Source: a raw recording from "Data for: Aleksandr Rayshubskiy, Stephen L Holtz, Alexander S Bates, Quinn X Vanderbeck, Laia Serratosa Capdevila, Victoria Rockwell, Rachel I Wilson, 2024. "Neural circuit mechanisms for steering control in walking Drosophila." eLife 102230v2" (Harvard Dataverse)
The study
The collection holds 177 two-photon trials of the central complex in living Drosophila, from four experimental and four control flies. Labels suggest that pump puffs (presumably ATP) were meant to activate P-EN1 neurons through the channel P2X2 while E-PG compass neurons were imaged.

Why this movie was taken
It is one control trial, inferred to carry P2X2 without the P-EN1 driver and GCaMP6f in E-PG neurons (60D05). Top: green is channel 1 (inferred GCaMP6f), magenta the red detector (source unknown). Bottom: green dF/F of the same field, black-red-yellow-white for 0 to 1.0; F is each pixel's 20th percentile. 250 frames, 0.2421 s each, 0 to 60.5 s. Inferred puffs at 0.9, 6.8, 14.2, 23.1, 30.5, 39.0, 46.1 and 53.3 s; substance, dose and site unrecorded. Each frame averages 3 volumes of 16 planes, so depths overlap. Smoothed, no motion correction: brain movement can change dF/F, and in dim recordings such as this fly's, scattered dF/F mottling is mostly noise. The neuropil is not named; scale and orientation are unknown; walking is not shown.

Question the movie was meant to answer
Does the green signal change over the trial, where, and does any change relate to the puff times?

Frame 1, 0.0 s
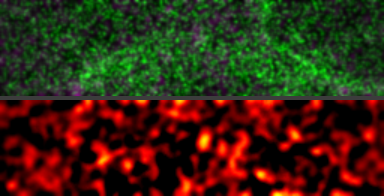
The E-PG neurons filmed here are the fly's compass cells. In other work, each has dendrites in one wedge of the donut-shaped ellipsoid body and sends its axon to the protocerebral bridge and the gall (PMC5440168). Mutual excitation and broad inhibition confine their activity to one bump in the ellipsoid body, about 100° wide, copied once in each half of the bridge, and the bump tracks heading. P-EN1 neurons receive this signal along with turning input, and return it to the ellipsoid body shifted by one wedge, so the bump rotates as the fly turns.

ATP opens P2X2, a cation channel, and should depolarise only cells that express it. This fly presumably lacks the P-EN1 driver, so the puffs test whether ATP, pressure or movement alone alters E-PG calcium, against a compass that can also move on its own.

Before the first puff, the E-PG arbors give weak GCaMP6f fluorescence in two sloping bands flanking a dimmer middle, with a thin tail leaving one side. This is probably an arc of the ellipsoid body seen obliquely, part of it out of view: in other flies of this collection the same layout forms a ring round a dim centre, carrying one broad bump. Resting calcium and indicator level both set this brightness, so it does not map activity. The dF/F peaks are small and scattered inside and outside the bands, as noise would be.

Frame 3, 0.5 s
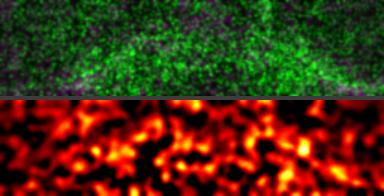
The E-PG arbors brighten modestly before the first inferred puff at 0.9 s, so if the timing is right, ATP cannot be the cause. Little differs at 0.2 s, but by 0.5 s GCaMP6f dF/F is higher along both sloping bands and in the dimmer tissue between them. The raw signal also climbs in tissue beyond the arbors, so the rise is not confined to E-PG arbor. The individual peaks still change place from frame to frame as noise does.

If this is calcium, GCaMP6f is fast enough to rise within one frame, and the cause could be a change in the fly's behaviour; in other work, the E-PG bump grows with turning speed (PMC5440168). The compass network would normally confine such a rise to one broad bump in the ellipsoid body, and none stands out. The arbors have also shifted by about 2% of the field height since the start, so brain movement bringing more fluorescent tissue into the imaged volume is the likelier cause.

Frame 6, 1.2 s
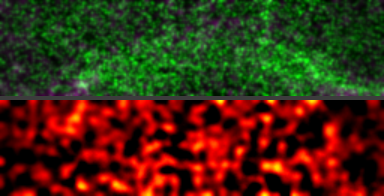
The E-PG arbors show no clear response to the first inferred puff at 0.9 s. In the roughly 0.3 s that follows, no bump forms and neither band brightens as a whole. GCaMP6f dF/F is lower than at 0.5 s, with fewer strong peaks, and those that remain keep changing place, inside the arbors and out.

The easing is already under way at 0.7 s, so it need not reflect inhibition by ATP. The arbors also jump back by about 3% of the field height between 0.7 and 1.0 s. The puff's pressure could have caused this, but so could the fly, and the earlier displacement had come with no puff. The modest rise at 0.5 s did not last and is better treated as movement than as an established calcium event.

A flat result is what a control lacking P2X2 in P-EN1 should give. It is weak evidence so far, since ATP may need longer to diffuse to the tissue, and a small bump could be hidden in so dim a recording.

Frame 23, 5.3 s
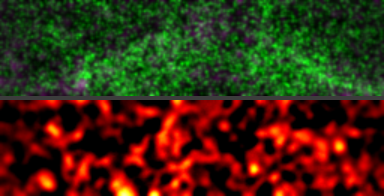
The E-PG neurons give no sustained response to the first inferred puff, now followed for more than 4 s. The two banded arbors keep about the same place and GCaMP6f brightness. dF/F peaks favour one band at 2.7 s and the other at 3.4 s, but neither grouping lasts, and the strong spots near the field edge at 5.3 s are no steadier. A compass bump in the ellipsoid body should cover a broad stretch of the arc and persist or travel smoothly; these are small, scattered peaks, closer to noise, though a weak bump could be hidden.

This strengthens the control result. Slow diffusion of ATP is now a less likely excuse, since P2X2 opens quickly once ATP arrives, and in an experimental fly of this collection E-PG fluorescence on one side of the ring rises 60 to 90% within about a second of each puff. The steady arbors also argue against a large, lasting displacement by pressure. Still, nothing here proves that ATP reached the tissue, so the absence of P2X2 in P-EN1 is only the expected explanation.

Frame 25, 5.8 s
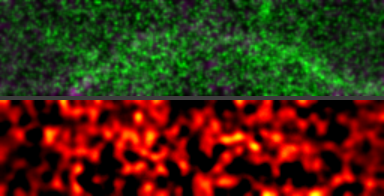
The E-PG neurons show no lasting calcium change over this half second, about 1 s before the second inferred puff at 6.8 s. A few stronger GCaMP6f dF/F patches at 5.6 s, one at the upper, inner end of one band and others spread through the opposite band, have broken up by 5.8 s into scattered peaks, with many in the dim tissue beyond the bands. A bump in the ellipsoid body should be one broad patch that outlasts a single frame, partly because GCaMP6f takes several hundred milliseconds to decay after a strong calcium rise, so noise is the better reading.

One sloping band keeps a fairly crisp outer edge while the outer end of the other looks fainter at 5.8 s. dF/F does not rise steadily along the crisp edge, so it probably marks dense arbor or indicator rather than firing. The fading could be noise or a slight brain shift. This unsettled, bump-free state is the baseline for judging the next puff.

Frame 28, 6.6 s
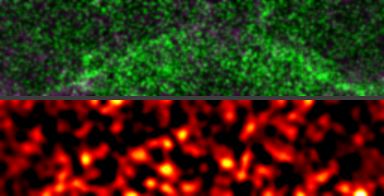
The E-PG neurons reach the eve of the second inferred puff, at 6.8 s, without forming a bump. By 6.6 s the GCaMP6f dF/F peaks lie more within the two arbor bands and less in the tissue above them, whereas at 6.1 s they spread well beyond the arbors. Several strong peaks occupy one band, but most were not there at 6.3 s, so they do not trace a bump that persists or travels. Weak E-PG activity is possible, but noise or a small brain shift explains this as well.

A thin process above one band, perhaps a neurite bundle, recurs in these frames. Its dF/F rises at 6.3 s and is largely gone by 6.6 s, too brief to count as calcium signalling. The band end that looked faint at 5.8 s is distinct again, which argues against a lasting loss of signal there. Any clustering that continues after the puff will have begun before it, so ATP could not have started it.

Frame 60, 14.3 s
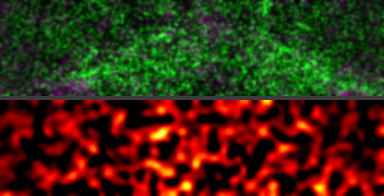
The E-PG neurons give no lasting response to the second inferred puff. The clustering seen at 6.6 s is gone by 7.8 s, about 1 s after the puff, when GCaMP6f dF/F is slightly weaker and has no strong focus. From 9.2 to 13.1 s the peaks regroup in different places, never as one broad patch that persists or travels along the arc. Two puffs have now failed to recruit a compass bump, as expected if P-EN1 lacks P2X2, though a brief, weak response could have been missed.

The thin process above one band stands out at 10.4 and 13.1 s, with strong dF/F at the later time, and is weaker at 14.3 s. It is probably a bundle of neurites leaving the ellipsoid body. A bundle drifting in and out of the imaged volume would explain this, but a local calcium rise remains possible. The two bands keep their overall arrangement while their edges sharpen and blur, consistent with noise or slight brain movement. At 14.3 s the third puff is only about 0.1 s old, too early to judge.

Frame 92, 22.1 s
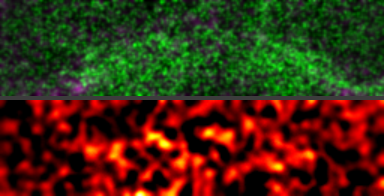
The E-PG neurons give no sustained calcium response to the third inferred puff, now followed for about 8 s. At 15.6 s, 1.4 s after it, GCaMP6f shows no bump, and by 17.0 and 18.2 s the strongest peaks have moved elsewhere without following a continuous path. Brightness in the bands creeps up by about 2% over the 2 s after the puff, but the tissue has shifted slightly by then, and so small a rise is within the usual fluctuation.

The most bump-like feature comes late. At 20.9 s a chain of peaks runs from the upper, inner end of one band into the dim middle, and part of it is still near that band at 22.1 s, beside a new patch in the middle. The strongest peak sits on the bright tip of that band's rim, where one also lay at 14.3 s but not at 17.0 s, and it is far narrower than the roughly 100° bump known from other work (PMC5440168). Dense arbor shifting slightly, or noise, would explain this, though weak, intermittent E-PG activity is possible. Starting almost 7 s after the puff, it is unlikely to be a direct P2X2 effect, and it precedes the fourth puff at 23.1 s.

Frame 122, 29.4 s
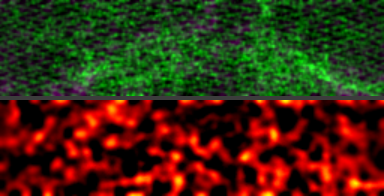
The E-PG neurons give no sustained calcium response to the fourth inferred puff, followed here for about 6 s. The clearest change is in the dim middle of the arc, where raw GCaMP6f fluorescence stays 10 to 25% above its low baseline from 22.8 to 24.5 s and then settles. It begins just before the puff at 23.1 s, so ATP did not start it, and the two bands do not brighten with it after the puff. At 23.3 s dF/F is strong at the inner end of one band and in a streak toward the thin process. Peaks recur near that end at 24.5 and 25.8 s, but shift back and forth, and by 29.4 s only scattered spots remain. A weak, brief bump at the crown of the ellipsoid body is possible; noise on a dim baseline, with slight movement, is at least as likely.

The chain at 20.9 to 22.1 s has broken up by 23.3 s, which weakens the case for E-PG activity there. The same band's narrow outer tail gains dF/F at 23.3, 27.0 and 29.4 s but not at 24.5 or 25.8 s. Small brain shifts would readily do this to a thin tract. From about 28.2 s the image grain becomes horizontally streaked and coarser, so fine dF/F detail is less trustworthy.

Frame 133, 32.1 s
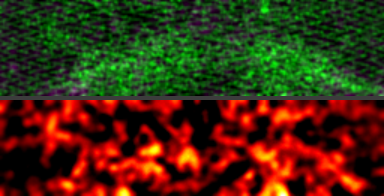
The E-PG neurons give their broadest rise of the trial so far around the fifth inferred puff at 30.5 s, but it is small and not cleanly tied to ATP. GCaMP6f dF/F is already raised in the dim middle at 29.9 s and forms a strong patch there at 30.4 s. At 30.6 s, as the puff falls, the rise spreads into one band, whose raw signal averages about 7% above its pre-puff level over the next second. The other band peaks later, near 32.1 s, about 10% above its low baseline. Strong peaks remain at 31.1 s, then break up by 31.6 s.

A rise starting in the middle and spreading along both sides of the ellipsoid body could be weak E-PG activity. Yet no single bump travels, and tissue outside the arbors brightens by about 4% too. Coarse, streaked grain also covers this whole interval, with pixel noise up by about a fifth, which inflates dF/F peaks where the baseline is low. Movement adds little here, since the arbors shift by only about 1 to 2% of the field height.

One such rise among five puffs cannot be called a response, and any contribution from the puff remains unproven.

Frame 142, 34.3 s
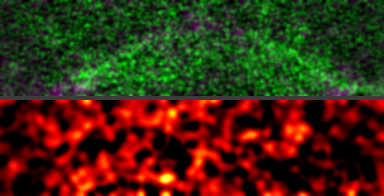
The E-PG neurons do not hold the rise seen around the fifth puff. By 32.6 s the strong GCaMP6f dF/F peaks inside both bands have broken up, and by 34.3 s the bands are back near their usual brightness. New peaks gather in the middle and the inner part of one band at 32.8 to 33.0 s, then scatter again. A compass bump should persist or slide between neighbouring wedges, and these peaks do neither. Nearly 4 s after the fifth puff, no sustained response has followed, as expected without P2X2 in P-EN1. The coarse, streaked grain lasts until about 33.8 s, so noise alone could produce many of these peaks.

The arbors themselves look different from moment to moment: one band's outer edge is a crisp line at 32.6, 33.5 and 34.3 s, but blurs at 32.8 to 33.0 s, when the arbors shift by about 1% of the field height and a short spur appears at its outer end. dF/F does not rise clearly along the crisp edges, so small brain movements, probably of the walking or breathing fly, explain this better than calcium.

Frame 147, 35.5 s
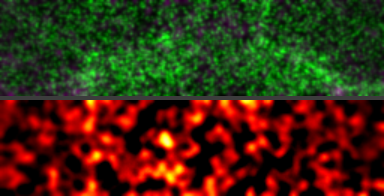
The E-PG neurons still form no steady bump about 5 s after the fifth inferred puff, and the sixth is more than 3 s away. The most notable feature is a compact GCaMP6f spot at 35.5 s near the upper, inner end of one band, bright in both raw fluorescence and dF/F, with a patch of peaks below it. Peaks lay close to that place at 34.5 s and, more weakly, at 35.0 s, but not clearly at 34.7 or 35.2 s.

Such a spot could be a brief calcium rise in a few E-PG arbors, but it is several times narrower than the bump seen in another control fly of this collection. It also lies by the bright tip of the band's rim, where dF/F follows small shifts of the tissue. Noise or arbor drifting through the imaged volume therefore fits better; the rim, crisp at 34.3 s, has dulled by 35.5 s, while the thin process above the other band is visible again. Whether the spot lasts into later frames is the useful test.

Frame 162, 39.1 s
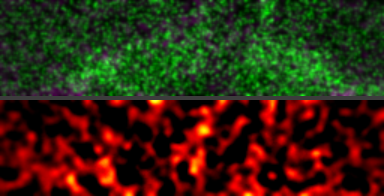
The E-PG neurons keep the compact spot from 35.5 s for about half a second, then largely lose it, so it passes only part of the test I set. At 36.0 s the GCaMP6f dF/F spot holds its place at the upper, inner end of one band, with new peaks on either side. It is weak by 36.7 s, absent at 37.4 and 37.9 s, and faintly back at 38.4 s. A brief calcium rise in a few arbors is possible, but a compass bump would cover a much wider stretch of the ellipsoid body than this. The return at 38.4 s coincides with clearer band rims, which favours dense arbor drifting through the imaged volume. A stronger cluster lower in the same band at 37.4 s is equally short-lived.

By 39.1 s the rim beneath the thin process has blurred and the process is prominent again. Peaks lie in the dim middle, but the sixth inferred puff is only about 0.1 s old, too early to attribute them to it.

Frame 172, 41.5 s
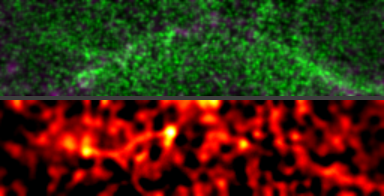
The E-PG neurons give no sustained calcium response to the sixth inferred puff, now followed for 2.5 s. At 39.6 s GCaMP6f dF/F is still low, as it was before the puff. Strong peaks then appear at scattered sites by 39.8 s and regroup in the outer part of one band at 40.8 s, but most of that cluster is gone at 41.1 s.

At 41.5 s both arbors change together: their rims sharpen, and dF/F rises along one band's rim, ending in a very bright spot at its upper, inner end, and along the other band's outer tail. The arbors shift by about 1% of the field height in the same frame step. A compass bump would light one broad sector of the ellipsoid body, not trace rims on both sides, and over the trial so far rim brightness goes with such shifts. The thin process also fades and the red-detector patch at one band's outer end weakens, so a brain shift is the likelier cause. A local calcium rise at the bright spot cannot be excluded from one frame.

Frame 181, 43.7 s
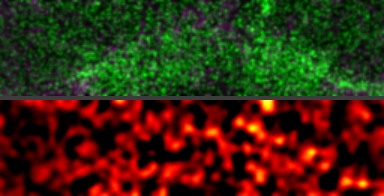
The E-PG neurons do not sustain the very bright spot of 41.5 s. By 41.8 s it has given way to weaker peaks on either side, and by 42.3 s no strong focus remains there. GCaMP6f dF/F peaks return near that site at 43.0 and 43.2 s but are gone by 43.7 s, repeating the on-and-off pattern I attributed to drifting arbor.

The other band, beneath the thin process, is steadier. From 42.8 to 43.7 s, peaks recur close to its inner, upper part, though they change shape from a patch to a rim-following streak to separate spots. Weak E-PG activity is possible, but the streaks follow the rim rather than filling a broad sector, so this is not a convincing bump in the ellipsoid body. The arbors sit displaced by about 1 to 2% of the field height from their usual place through these frames, and the thin process becomes clearer from 42.8 s, with a strong dF/F spot at 43.7 s, so brain movement is at least as likely. Starting nearly 4 s after the sixth puff, the clustering is unlikely to be a direct P2X2 effect.

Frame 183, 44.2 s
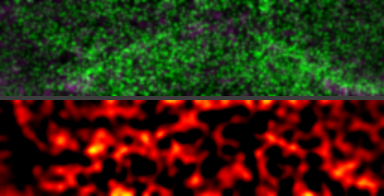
The E-PG neurons do not sustain the clustering that recurred beneath the thin process from 42.8 s. At 44.0 s a GCaMP6f dF/F streak still lies near that band's inner end, with a patch inside the opposite band. By 44.2 s both have broken up, leaving a stronger spot toward the outer part of the opposite band and only a weak, rim-following line where the cluster had been. A compass bump in the ellipsoid body would persist or slide along the arc, so this weakens the case for E-PG activity.

The first band's outer tail keeps raised dF/F throughout, and the arbors remain displaced by about 1 to 2% of the field height, while the thin process, still extended at 44.0 s, shortens. The tail is probably an E-PG axon tract leaving the ellipsoid body, and one edge of it brightens whenever the tissue sits this way, so a small brain shift probably explains these changes, though weak local calcium in the tail is possible. The seventh inferred puff is still about 2 s away, so this is again baseline variation.

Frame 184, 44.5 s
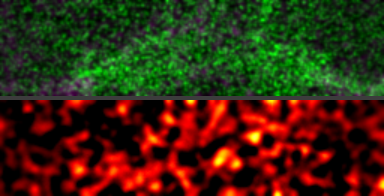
The E-PG neurons shift their strongest GCaMP6f dF/F into the dim tissue between the bands within one frame. Two adjacent peaks appear there, and a third marks the upper, inner end of the band beneath the thin process, where raw fluorescence is also brighter. That tissue was mostly quiet at 44.2 s, so this is not a bump sliding from a neighbouring site. The spot in the outer part of the opposite band has gone.

A rapid calcium rise in a few E-PG arbors is possible, but the raw signal between the bands rises little, and a low baseline there can inflate dF/F. The arbors move back by about 1.5% of the field height in this same step. Both rims also blur, and the outer tail beneath the thin process loses most of its raised dF/F, which weakens the case for lasting calcium there. Noise plus this small brain shift remains likelier. The seventh inferred puff is still 1.6 s away, so ATP from it cannot be the cause.

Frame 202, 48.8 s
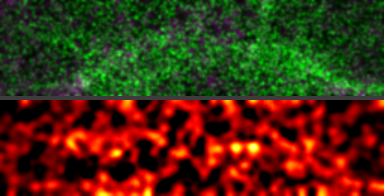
The E-PG neurons give no sustained calcium response to the seventh inferred puff, at 46.1 s. GCaMP6f dF/F is scattered at 46.7 s and weaker at 47.4 s, when a large direct P2X2 response should still be visible. A branched patch appears at 48.1 s, between the dim middle and the inner part of the band opposite the thin process, and a compact spot lies close by at 48.4 s, but both are gone by 48.8 s. Two compact peaks then lie at and just inside the inner end of the other band. A bump moving that far between samples cannot be excluded, but each focus is much narrower than a compass bump and they occupy separate sites.

The strongest peaks before the puff, at 45.9 s, come as the rims are crisp and dF/F follows one of them, as at 41.5 s. By 46.7 s most of those peaks are gone, so brain movement probably contributes. The outer tail beneath the thin process stays raised at 46.7 s, but that rise also began before the puff, and the tissue is again displaced in the direction that brightens this edge of the tail.

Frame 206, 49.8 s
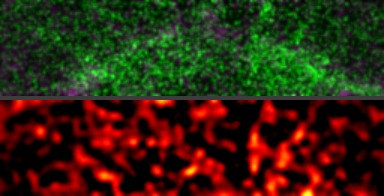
The E-PG neurons do not keep the two compact peaks of 48.8 s. By 49.1 s neither remains as a strong focus, and no continuous path links them to later ones. GCaMP6f usually leaves a fading signal after a strong calcium rise, so such an abrupt loss favours noise or tissue displacement over a travelling compass bump.

The brain does move here: the arbors shift by about 2% of the field height between 48.8 and 49.6 s and stay there at 49.8 s. By then dF/F has thinned over much of the field, but streaks and spots gather in the band beneath the thin process. Raw fluorescence is also stronger there, against a darker middle, so weak E-PG activity is possible. The cluster was not there at 49.6 s, though, and with the tissue newly displaced, arbor carried onto places with a lower baseline could produce it.

Nearly 4 s after the seventh puff, with the eighth still 3.5 s away, neither the cluster nor the shift is timed like a direct effect of a puff.

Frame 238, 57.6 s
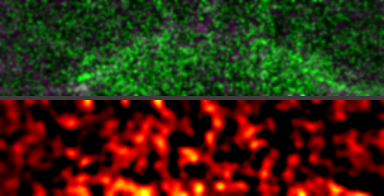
The E-PG neurons give no sustained calcium response to the eighth inferred puff, at 53.3 s, now followed for about 4 s. At 53.7 s GCaMP6f dF/F has a peak low in the inner part of one band and another at the inner end of the band beneath the thin process. By 54.9 s neither remains, so they are not a convincing bump, though a brief, weak response is possible. A peak returns near the second site at 56.4 s and is gone by 57.6 s. The cluster of 49.8 s had already dispersed by 51.0 s.

The brain keeps drifting slowly: the arbors in both detector channels now sit 2 to 3% of the field height from where they were at 46 to 48 s. This accounts for the dF/F along the field's lower margin at 57.6 s, mainly below the band opposite the thin process, and for the outer tail, where the edge entering darker tissue gains dF/F while the edge left behind loses it. That is displacement of a bright tract, not firing. The tail was already raised at 52.5 s, before the puff, as the drift was under way.

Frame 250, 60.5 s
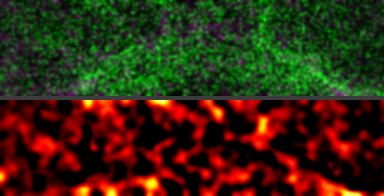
The E-PG neurons end the trial without a recognisable compass bump, about 7 s after the eighth inferred puff. Two strong GCaMP6f dF/F peaks between the dim middle and the band opposite the thin process at 58.1 s are gone by 58.6 s.

The other band's outer tail seems more persistent: dF/F along its lower edge stays raised from 57.6 to 59.5 s, nearly disappears at 60.0 s and returns at 60.5 s. The brain is now at its furthest drift, about 3 to 4% of the field height from its place at 48 s. Followed with that drift, the tail is no brighter than before, so it is probably an E-PG axon tract that has moved onto a darker baseline. At 60.5 s the thin process also gains dF/F, as it has done on and off throughout.

Across eight puffs, the two bands change by about 1% on average in the second after each puff, no more than at random times, with only the fifth followed by a larger rise, amid coarse noise. In an experimental fly of this collection one side of the ring rises 60 to 90% after each puff. No repeatable response appears here, as expected without P2X2 in P-EN1. Responses below about 2% could be hidden, and ATP delivery remains unverified.

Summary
E-PG neurons carry the fly's heading. In other work, mutual excitation and broad inhibition hold their activity in one bump, about 100° wide in the ellipsoid body (PMC5440168), and P-EN1 neurons rotate it as the fly turns. ATP should excite only cells carrying P2X2, and this control presumably lacks the P-EN1 driver.

The E-PG arbors kept two dim, sloping bands from 0 to 60.5 s, probably an arc of the ellipsoid body seen obliquely, since other flies of this collection show the same layout as a ring with one bump. GCaMP6f dF/F rose modestly at 0.5 s, before the first puff, as the brain shifted, and had eased by 1.2 s. The dim middle brightened from 22.8 to 24.5 s, and both bands rose by several per cent from 30.6 to 32.1 s, amid coarse, streaked grain. Compact clusters came and went: at one band's inner end at 35.5 to 36.0 s, and beneath the thin process at 42.8 to 44.0 s. Peaks recurred in the same place in the next frame little more often than chance. From about 49 s the brain drifted by 3 to 4% of the field height, brightening one edge of the outer tail. Noise and movement explain most changes, though weak E-PG activity cannot be excluded.

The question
The movie answers partly. Green signal fluctuates throughout, in both bands, the dim middle, the outer tail and the thin process, but no sustained, repeatable change follows the eight inferred puffs. The bands change by about 1% on average in the second after a puff, no more than at random times, whereas one side of the ring rises 60 to 90% in an experimental fly of this collection. The rises near 23 and 30.5 s both began in the dim middle just before the puff; only the fifth puff was followed by a clear rise in the bands, about 7% in one of them. A large or repeated response is excluded; one below about 2% could be hidden. Without proof of ATP delivery, the result fits missing P2X2 but does not establish it.

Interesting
1. The E-PG neurons show no recognisable bump, even between puffs, while another control fly without puffs shows a strong, moving one. A second trial of this fly lacks one too. The compass may be weakly active, the indicator too dim, or a stationary bump absorbed into the baseline. I am fairly sure none is identifiable, but unsure why. Rotating a visual cue, with brighter GCaMP and a separately measured baseline, would test this.

2. One band's outer tail gains dF/F repeatedly, notably at 44.2 s and from 57.6 to 60.5 s. It is probably an E-PG axon tract, perhaps toward the gall. In other flies a similar tract brightens with the bump, but here its edges follow the tissue's displacement, so movement is the likelier cause. Motion correction against a calcium-insensitive marker would settle it.

3. Red-detector patches recur beside both bands' outer ends, and similar patches flank the ring in other flies. They could be autofluorescence of neighbouring tissue or real label; their identity is a guess. Imaging an unlabelled fly and collecting spectra would help. They shift roughly with the arbors, so they could help track brain movement.

